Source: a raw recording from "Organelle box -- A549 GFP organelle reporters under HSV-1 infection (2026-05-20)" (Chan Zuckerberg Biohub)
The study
An archive of live A549 human lung adenocarcinoma cells, each well carrying one GFP-tagged organelle marker, either uninfected or infected with mCherry-tagged herpes simplex virus 1 (HSV-1) at MOI 3, imaged on a spinning-disk confocal.

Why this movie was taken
It is one field of well B5 (infected; 16 fields, which may overlap and are not independent replicates). Uninfected fields with the same marker come from well A5. It was not chosen for what it shows and may be uneventful. Top left: GFP-tagged RPL36, a ribosome marker (maximum projection, possibly not spanning the cells' whole depth). Top right: label-free phase reconstructed from brightfield, one plane. Bottom left: the virus's mCherry, which fills infected cells, one plane. Bottom right: Hoechst (DNA), one plane. Eight frames, at 0, 3, 6, 9, 12, 15, 18 and 21 h after virus was added; 0.349 µm per pixel. Cells can move, divide or detach unseen between frames. Fluorescence is shown at gamma 0.7 with fixed contrast; the brightest parts can saturate. Bleaching, drift and focus are uncorrected.

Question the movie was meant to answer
How, if at all, do the RPL36 signal, cell shape, nuclei and viral mCherry change over 21 h after virus is added?

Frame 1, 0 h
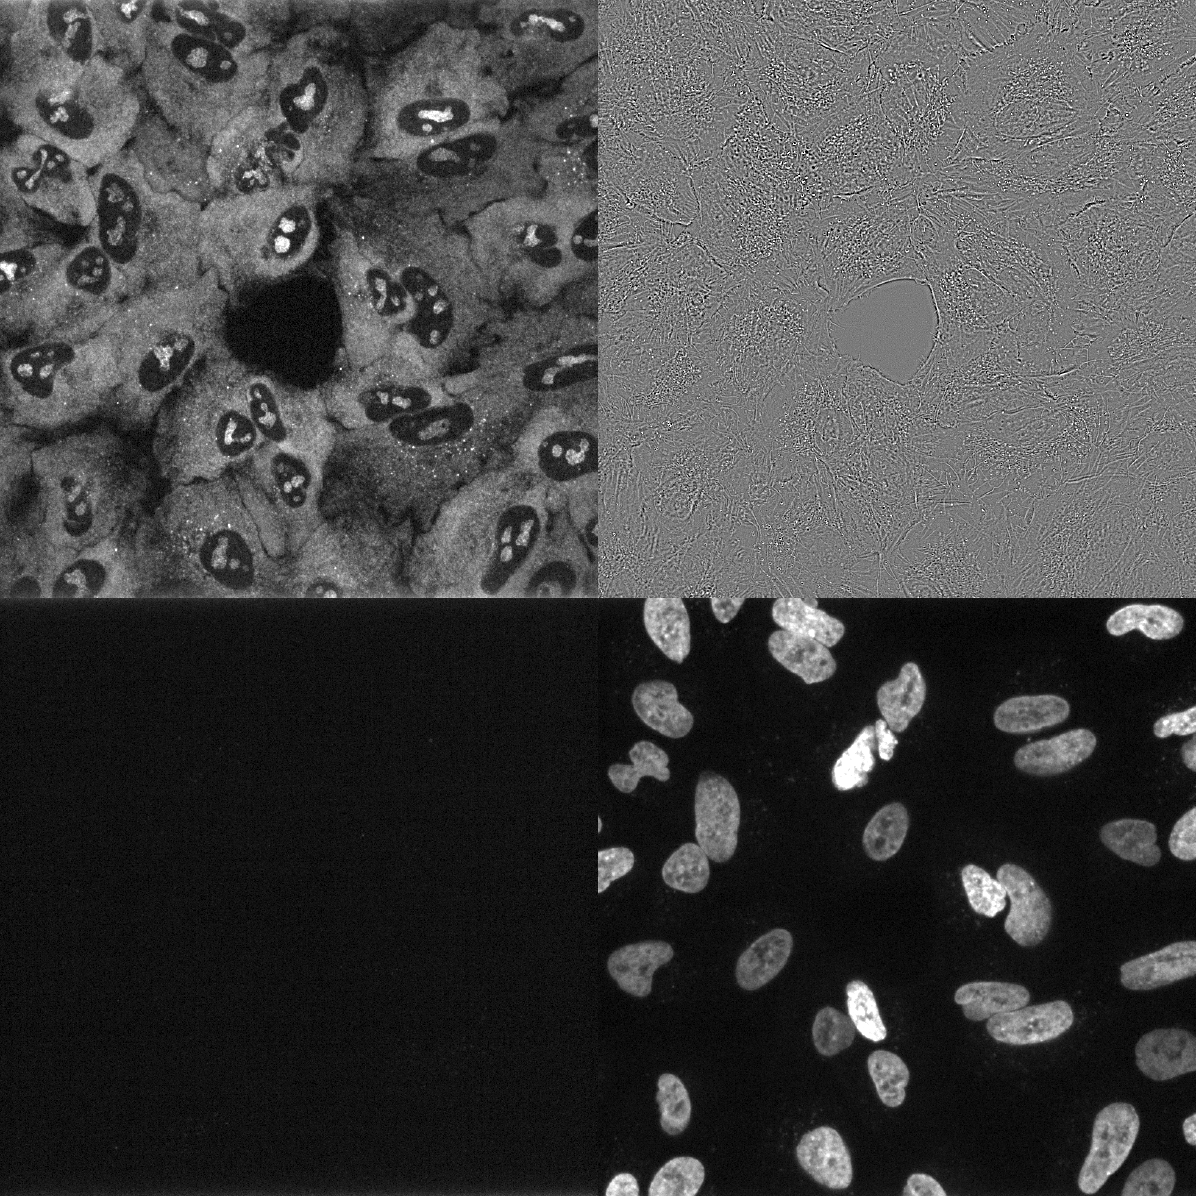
These A549 cells form a nearly confluent, flat epithelial sheet, and the GFP tag on RPL36 follows their large ribosomal subunits from assembly to use. RPL36 is made in the cytoplasm, imported into the nucleus and built into pre-60S particles in the nucleolus, which are then exported to translate mRNA. The frame shows both ends of that route: RPL36 is concentrated in one to several rounded or lobed nucleoli per nucleus and spread through the cytoplasm, while the nucleoplasm, probably crossed only in transit, stays dark. Some cells also carry small cytoplasmic RPL36-GFP puncta of unknown identity, perhaps lysosomal or aggregated protein.

HSV-1 has no ribosomes, so it must translate its proteins on this machinery while replicating its DNA in the nucleus. In other work, infection degrades host mRNA, reorganises nucleoli, pushes chromatin to the nuclear edge and rounds cells up. The experiment asks whether such changes appear here.

At 0 h the cells have no detectable viral mCherry, as expected before viral genes have been expressed. They are spread around one cell-free gap, and most nuclei are smooth ovals with textured chromatin. A few are brighter and more compact or lobed, notably one cluster above the gap, so some nuclear irregularity predates any viral effect.

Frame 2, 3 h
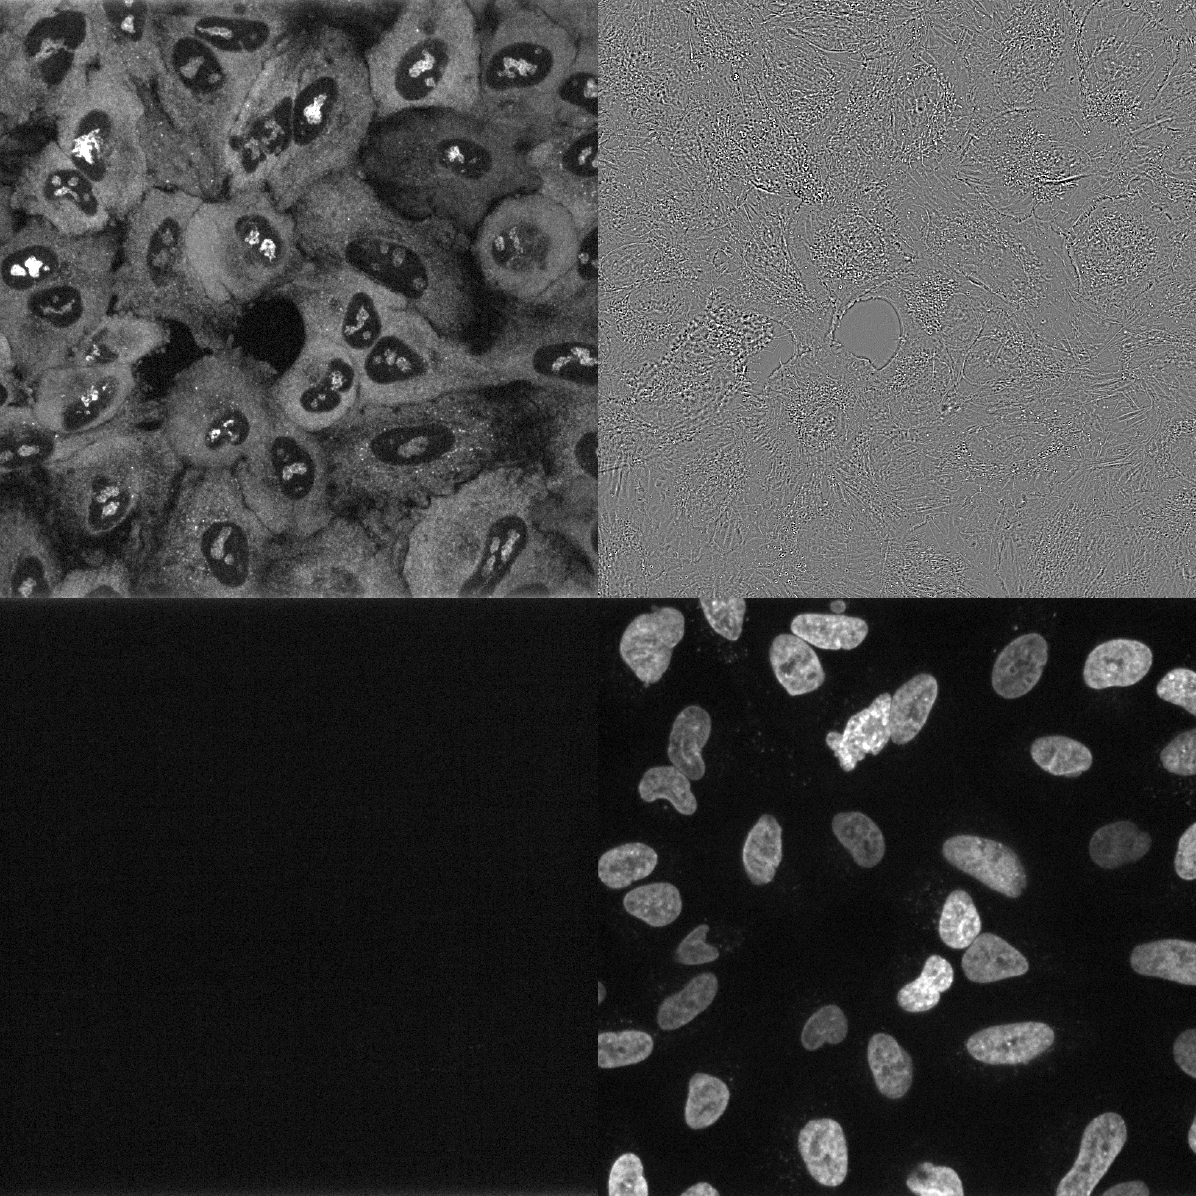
The sheet is still behaving like a motile epithelium, with no clear sign that the virus has taken over. The cells bordering the gap have moved inward and met across it, leaving two smaller openings, and many nuclei have shifted or rotated against their neighbours, so individual cells are hard to match across 3 h. Uninfected A549 cells with the same marker close their gaps too.

No cell shows viral mCherry. In other work HSV-1 expresses its first genes within a few hours of entry, so infection may be under way before enough reporter has been made and matured to detect.

In several cells RPL36 stands out more strongly in nucleoli that look brighter and more jagged, while the cytoplasm is somewhat dimmer. Viewed alone this could suggest more ribosome assembly or slower pre-60S export. Uninfected cells show a similar cytoplasmic dimming and a similar number of very bright nucleoli over the same 3 h, so bleaching, focus and cell-to-cell variation are enough to explain it and no viral effect on nucleoli can be claimed yet. Nuclei keep their textured chromatin without a peripheral shift, and the bright lobed nucleus above the gap persists.

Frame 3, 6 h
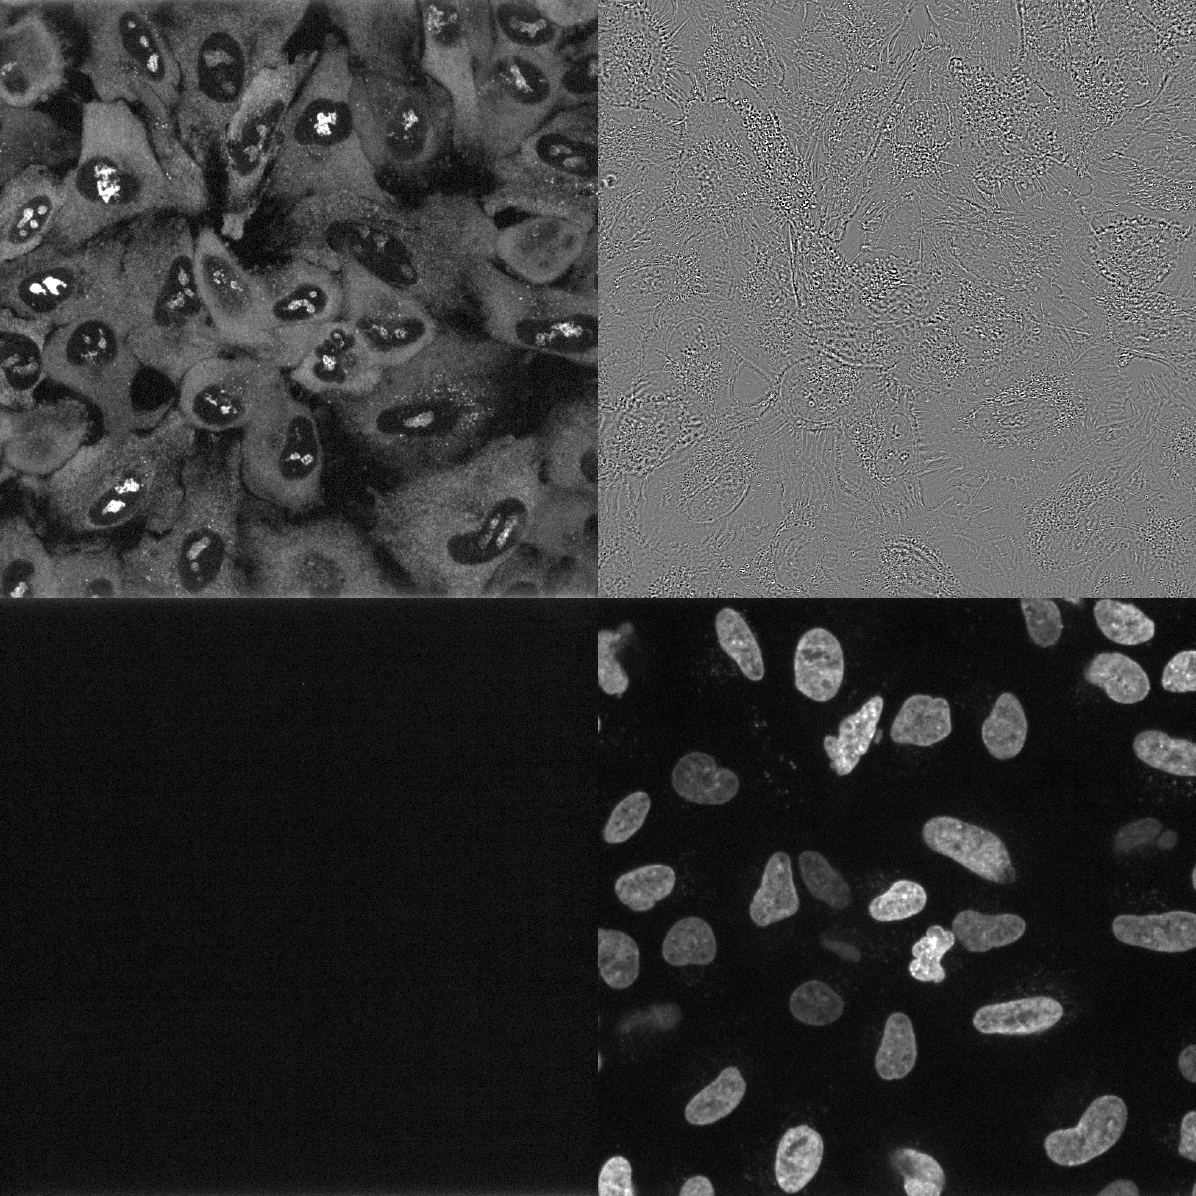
The sheet keeps rearranging, and a few cells may be starting to lose their spread shape. Cells have filled the larger opening and narrowed the smaller one, while dark clefts have widened between some neighbours, so cell cover falls slightly, from about 89% to 83% of the field; uninfected fields gain cover over the same hours. The cell with the bright, irregular nucleus has drawn into a narrow, tailed shape, and one cell on the right has a thicker, more contrasted phase border. Its RPL36-filled nucleoli are no longer distinct and its nucleus is dim and uneven, which could be early rounding, stress or simply a nucleus lifted out of the Hoechst plane.

No cell has detectable mCherry, so these changes cannot be assigned to virus cell by cell. In other work HSV-1 is well into gene expression by 6 h, but reporter timing is unknown here.

Most cells retain RPL36 in bright, often compact nucleoli against a dimmer cytoplasm. Uninfected cells dim in the cytoplasm by a similar amount by 6 h and keep comparably bright nucleoli, so this trend probably reflects bleaching and variation between cells more than slowed pre-60S export. Most nuclei keep dispersed chromatin; one bright bilobed nucleus appears more lobed.

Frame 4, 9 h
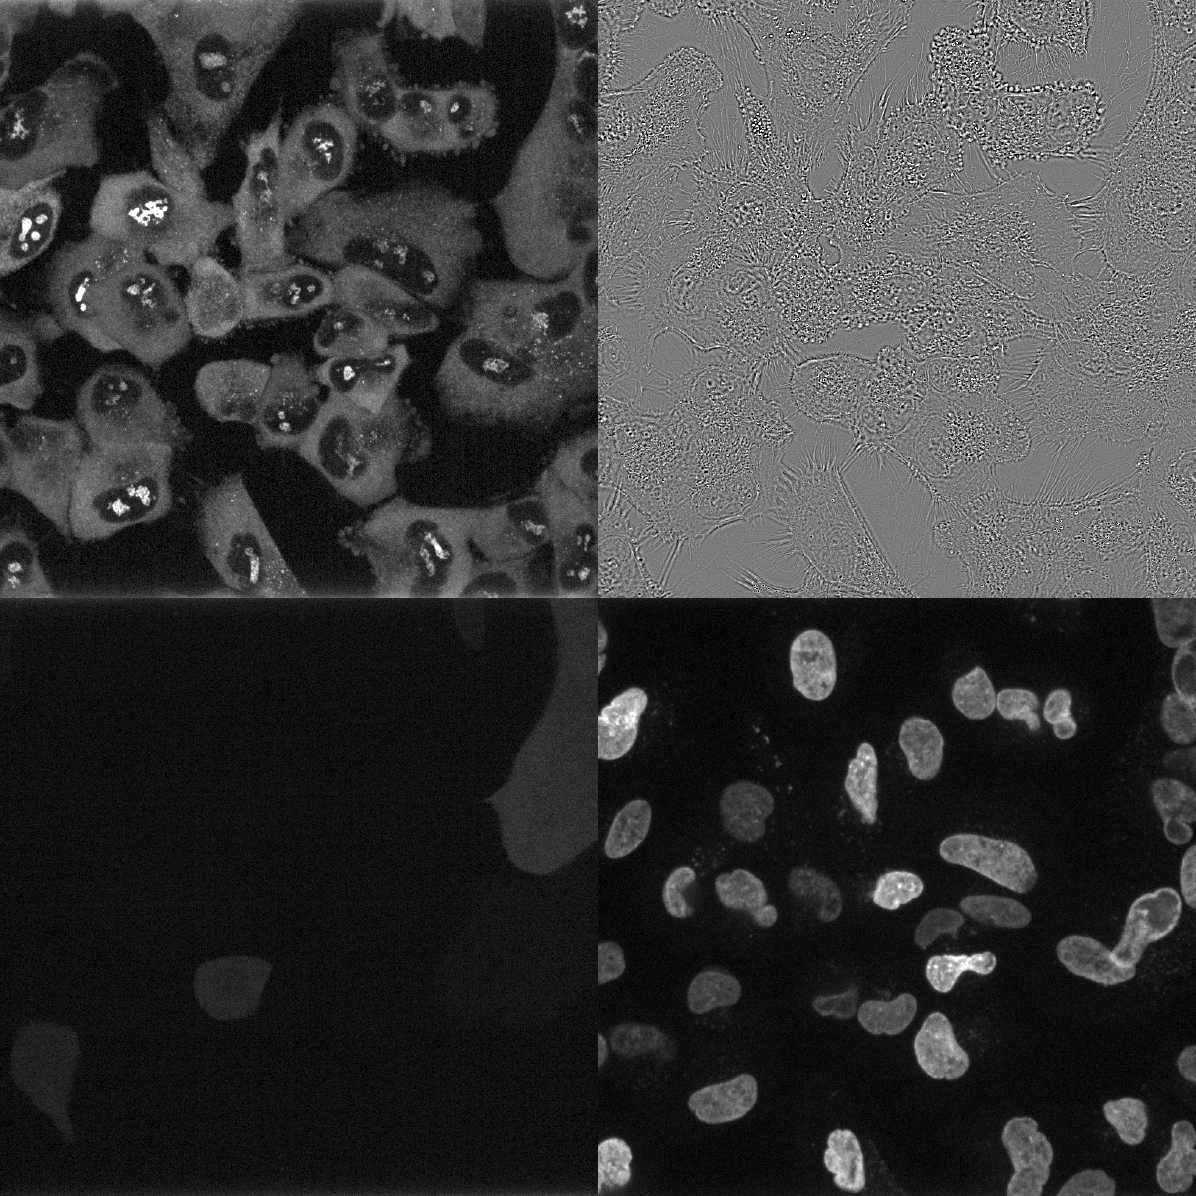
The virus is now expressing its genes visibly: mCherry has appeared in a few cells, brightest in a large cell body at the right edge, weaker in three smaller ones, one of them at the upper edge, and barely detectable in another large cell. The epithelium is also coming apart. Cells have pulled in and opened wide gaps crossed by thin fibres, probably retraction fibres still anchored to the substrate, and cell cover has dropped from 83% to about 63%. One upper cluster of mCherry-negative cells is already blebbed. Uninfected sheets with this marker stay spread and keep filling their gaps, so retraction belongs to the infected culture even though many retracting cells lack mCherry. With MOI 3, these cells may be infected but below detection, or responding to infected neighbours.

The brightest mCherry-positive body seems to hold several nuclei, and the faintest spans two, so fusion is possible, but overlap or prior multinucleation would look similar. In both, one nucleus already looks hollow with a bright DNA rim, the first hint of chromatin displaced to the edge. Two of the smaller positive cells lack clear RPL36-filled nucleoli and have dim nuclei. This could be nucleolar disruption or out-of-plane nuclei; one rounded mCherry-negative cell looks similar. Elsewhere nucleoli persist with no uniform RPL36 loss. More nuclei are indented, crescent-shaped or lobed, perhaps deformed by retraction as well as infection.

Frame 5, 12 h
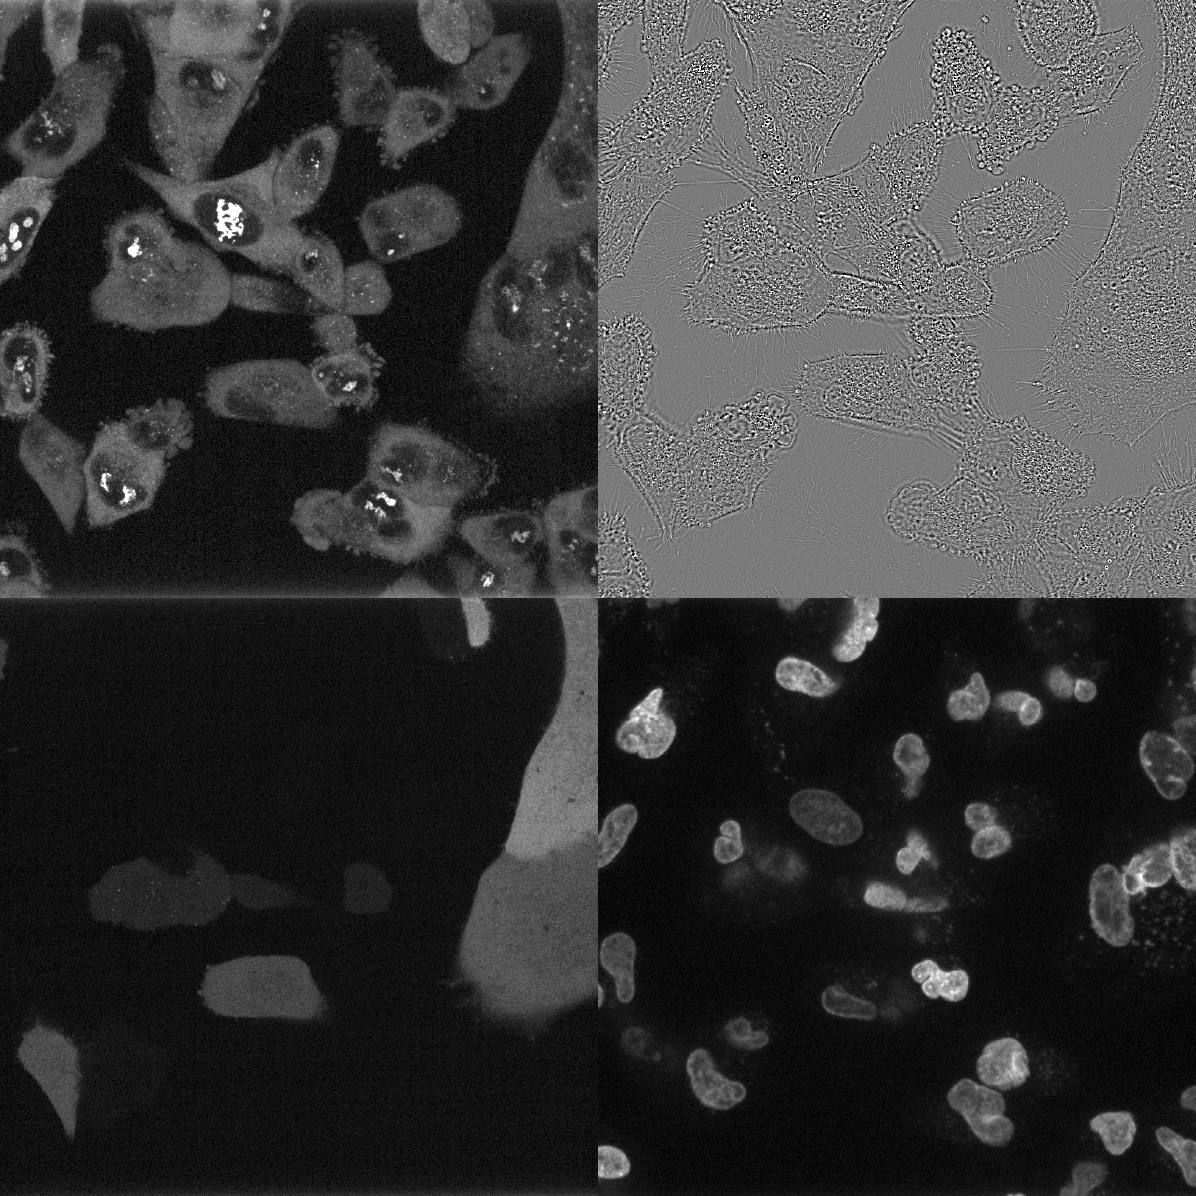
Viral gene expression is rising and appearing in more cells: mCherry has strengthened in the cells already positive and now shows weakly in several others, as staggered infection or expression would produce. The two large right-hand cells differ almost twofold in mCherry across a sharp boundary, so their cytoplasms are probably not mixing freely, although either could still be multinucleate.

The elongated positive cell below the central cluster has a dark nucleus without bright RPL36-filled nucleoli and Hoechst concentrated at its rim, and both large right-hand cells have rim-bright nuclei too. This strengthens the case for nuclear remodelling, probably with viral replication compartments displacing chromatin. Nuclei of clearly positive cells show little nucleolar RPL36 contrast, whereas most mCherry-negative cells keep bright nucleoli. The link is not uniform: the lower right-hand cell still holds RPL36-rich nucleoli inside its nuclei, together with many cytoplasmic puncta. The weakly positive central cell shows no clear nucleoli of its own; the bright one at its upper edge belongs to an adjoining cell with almost no mCherry.

Many mCherry-negative cells have retracted further, with beaded or blebbed edges and more lobed nuclei, while the brightest positives stay smooth-edged. Contractile stress, early infection or a failed infection could explain this, so mCherry alone does not track cell damage.

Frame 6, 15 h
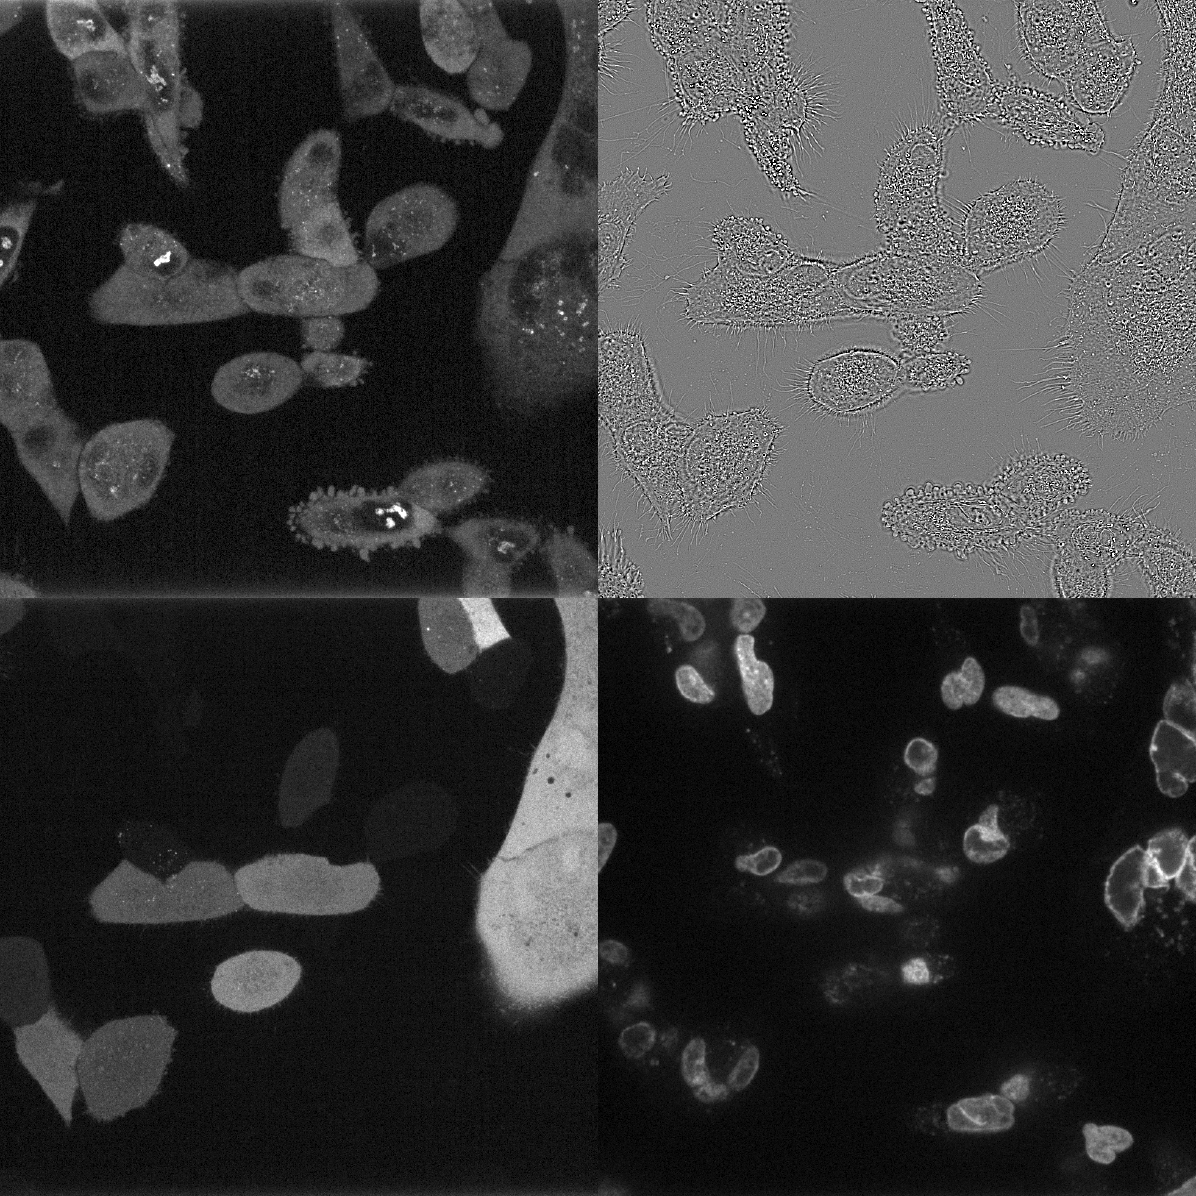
Infection is spreading through the visible population, and nucleolar loss now tracks viral expression. More cells carry mCherry, and earlier positives are brighter. Nucleolar RPL36 barely rises above the cytoplasm in positive nuclei but stands about twofold above it in negative ones. In the lower-left cell that had bright RPL36-rich nucleoli and almost no mCherry at 12 h, apparently the same cell now has clear mCherry, only small RPL36 puncta, and a nucleus in rim-bright lobes. The brightest remaining nucleoli are in cells with little or no mCherry, including a heavily blebbed one.

Rim-bright, hollow nuclei are now common, as expected if expanding viral replication compartments push chromatin outward (PMC6832731). The lower right-hand cell has lost its nucleoli too; its remaining bright RPL36-GFP puncta lie outside the nuclei and coincide with Hoechst-channel spots, so they are probably lysosomal or autofluorescent. The two large right-hand cells now nearly match in mCherry, but a thin seam remains, so the lower one probably caught up by its own expression. Cytoplasmic RPL36 persists, suggesting that existing ribosomes remain while new assembly is disrupted, though GFP cannot report translation.

The elongated positive cell has rounded into an oval. In the centre, two small positive pieces have given way to one evenly labelled body, either a single cell emerging from under its neighbour or an early fusion. Cell cover has fallen to about 40%, and some mCherry-negative cells, including the central one with the brightest nucleoli, are no longer found where they were; they may have detached, moved or lost that signal.

